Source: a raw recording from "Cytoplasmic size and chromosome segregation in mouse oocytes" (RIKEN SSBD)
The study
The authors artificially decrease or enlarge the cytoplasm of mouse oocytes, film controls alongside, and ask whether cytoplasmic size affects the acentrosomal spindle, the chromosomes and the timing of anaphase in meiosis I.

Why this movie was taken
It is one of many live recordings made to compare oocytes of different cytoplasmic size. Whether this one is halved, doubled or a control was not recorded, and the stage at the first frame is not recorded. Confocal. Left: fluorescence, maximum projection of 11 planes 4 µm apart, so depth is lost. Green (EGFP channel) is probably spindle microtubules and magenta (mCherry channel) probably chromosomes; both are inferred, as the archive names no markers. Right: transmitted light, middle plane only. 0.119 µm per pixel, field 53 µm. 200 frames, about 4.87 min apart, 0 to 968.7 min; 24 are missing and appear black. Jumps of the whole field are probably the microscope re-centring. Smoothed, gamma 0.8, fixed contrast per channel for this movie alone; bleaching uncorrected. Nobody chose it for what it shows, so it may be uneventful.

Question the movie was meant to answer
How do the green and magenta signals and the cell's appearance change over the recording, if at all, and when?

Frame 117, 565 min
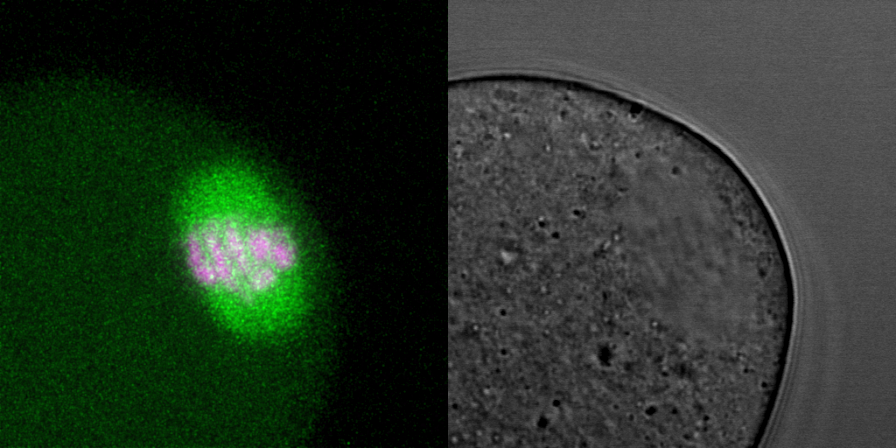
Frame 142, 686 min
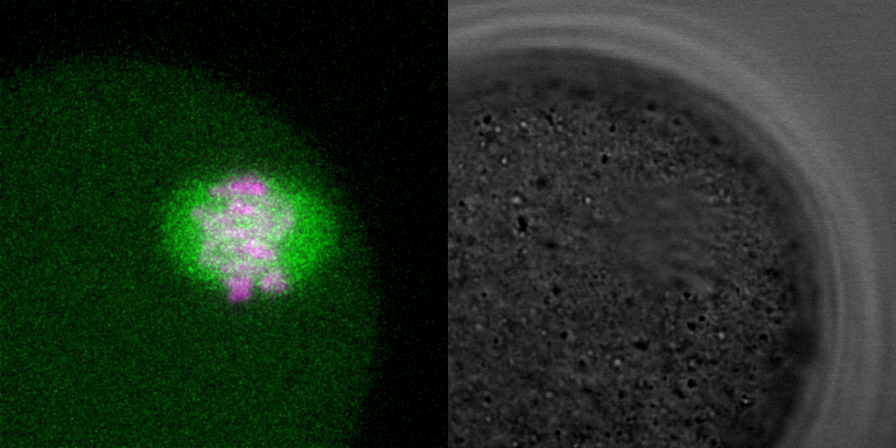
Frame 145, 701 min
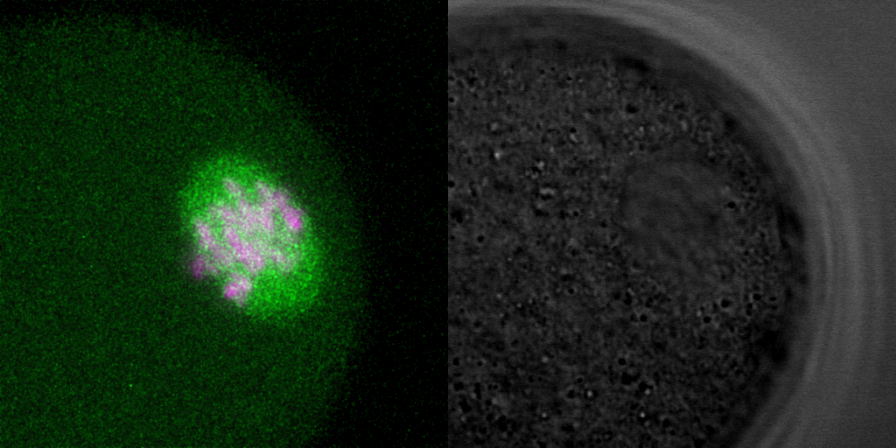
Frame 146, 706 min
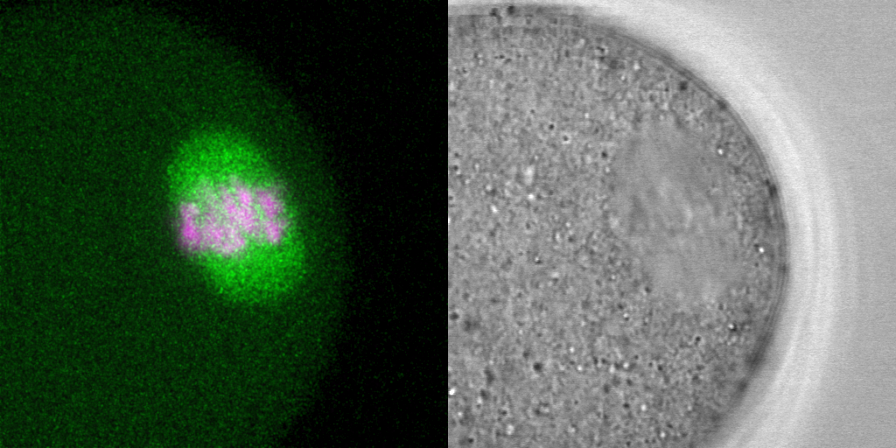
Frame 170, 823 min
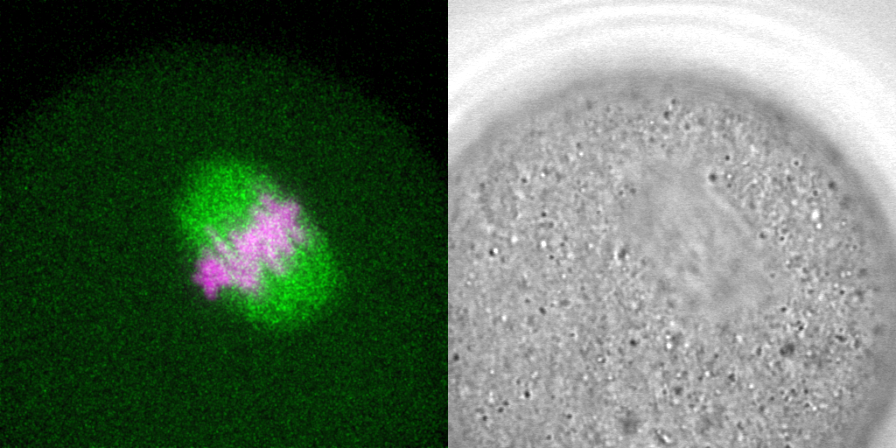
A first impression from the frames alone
Bipolar spindle with bivalents in an equatorial belt holds for hours without anaphase. The frames show a bipolar spindle with many rod-shaped bivalents in a belt at 565, 706, 823 and 969 min, but never two separating sets or a polar body. By the notes this is more than 15.5 h after nucleolus loss, against about 6-9 h to separation in three sister recordings. Known: smaller cytoplasm can strengthen the mouse oocyte checkpoint, and DNA damage can hold meiosis I through it. Inference: the cell (about 60-63 µm, perhaps halved) is in a checkpoint or damage arrest. A spindle that looks nearly aligned yet never divides is the main unexplained feature. Phototoxicity or low APC/C activity would look the same here.

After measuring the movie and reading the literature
One mouse egg cell never divides
One mouse egg cell out of four that were filmed lined up its chromosomes on a two-poled spindle but did not pull them apart in nearly 16 hours, whereas the other three did so about 6 to 8.5 hours after their nucleus broke down; the film cannot say what held it back.

Tests that would name the cause could not be run: no checkpoint, damage or cyclin marker, no inhibitor, no recorded size class or light dose, and no sister of matching size. What follows is what is seen in 1 of 4 movies.

The nucleolus is visible at 24 min and gone at 29 min. A bipolar spindle of about 25 µm is present by about 140 min and the chromosomes form a belt by about 220 min. They are still in one belt at the last frame, about 15.7 h after nuclear breakdown. The three sisters separate their chromosomes about 6, 7.9 and 8.5 h after breakdown. A two-set test fires in every sister after anaphase; in the main cell it fires only in prometaphase, and its highest later value is 0.27 against 1.0. The first reader's description is right, and the hold begins earlier than stated.

Could the projection have made this? It removes depth, so sets stacked along the optical axis would overlap, and the spindle is near end-on for up to 73 min. But 110 of 136 frames after 200 min are side views, including the last, all with one belt, and gaps in the recording are at most about 15 min. A hidden normal division is very unlikely. Total magenta stays level, but it also did in other3, which divided with both sets in view, so that measure adds little alone. Spindle shape changes at 380-404 and 640-660 min are probably changes of viewpoint.

Measurements against a checkpoint reading: the belt is no thicker than in two sisters before division, so no fault of alignment is shown; and a chromosome at the rim outside the spindle, frequent late on (31/39), is as frequent in other4 before it divides (21/24). Published arrests have this same look both with the checkpoint on, after DNA damage, and without it, when APC/C is not activated. The movie cannot choose.

The cell fits at about 59 µm against 68-69 µm in two sisters, about 0.63 of their volume and 0.53-0.71 across settings, from partial arcs; other4 overlaps it and is unreliable. Halved is plausible, not shown.

The nearest paper opened is PMC5665484. The source paper could be read only as an abstract. Metaphase I arrest with a normal-looking spindle is well described; nothing new is left beyond one more unexplained case, useful mainly to check against the authors' size key and count of non-dividing oocytes.

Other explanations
1) APC/C not activated for reasons other than the checkpoint (poor competence, cyclin B3-like defect): about 30%. For: normal spindles with unsegregated bivalents and no persistent checkpoint in PMC9295060. Against: nothing here; untested. 2) Phototoxicity or culture acting directly on the cell cycle: about 15%. For: long filming of a possibly manipulated cell. Against: 3 of 3 sisters filmed at similar intervals divide, one (other4) without visible zona; spindle persists to the end. Light dose unknown. 3) Division delayed beyond the end of filming: not excluded, overlaps with all causes. 4) Anaphase missed or hidden in depth: below 3%. For: a maximum projection, with up to 73 min near end-on, could hide two sets stacked along the optical axis. Against: side views before and after show one belt on one spindle with all the magenta; sisters' sets never rejoin; no two-set frame after 161 min. 5) Kif11-haploinsufficiency-like poor elongation (PMC12457643): below 5%. Against: spindle about 25 µm and clearly bipolar by 140 min. For: it later shortens to 20-22 µm, but other2 shortens too and divides.

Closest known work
Nearest: PMC5665484 (passages opened): mouse oocytes with DNA damage arrest in meiosis I through the checkpoint, bivalent tension kept, no obvious morphometric change. Same: look of the arrest. Differs: damage deliberate and measured. PMC4659839 (opened): untreated oocytes complete meiosis I over about 11 h after nuclear breakdown; damage blocks it at 15 h, and the Mps1 inhibitor reversine was used to test this. Differs: cause tested. PMC9295060 (opened): metaphase I arrest, normal spindles, no APC/C activation, no persistent checkpoint. Differs: gene knockout. PMC12457643 (opened): delay or block with poor spindle elongation. Differs: elongation defect absent here. PMC13490734 (opened): mild damage arrests cumulus-enclosed but not denuded oocytes. Left as new: nothing beyond one more arrested oocyte, cause unknown.

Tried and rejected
Rim chromosome as a sign of a live checkpoint signal: rejected, since other4 shows it equally and divides, and the count depends on threshold. Level magenta as sole proof of no division: rejected, since other3 stays level through its division. First size fit gave only 6 and 8 usable frames for other2 and other4; repeated with looser arcs and three edge levels, still on the green outline of the projection. Correction: the script in a check is commented as transmitted light but measures green; my earlier wording was wrong. Size comparison with other4 rejected (fits 57-86 µm). Sister alignment in the last hour: no side-view frames for other2, few for other3. Brightness between movies not compared, as contrast is set per movie. Sister spread values after division mix two chromosome sets and serve only as positive controls.

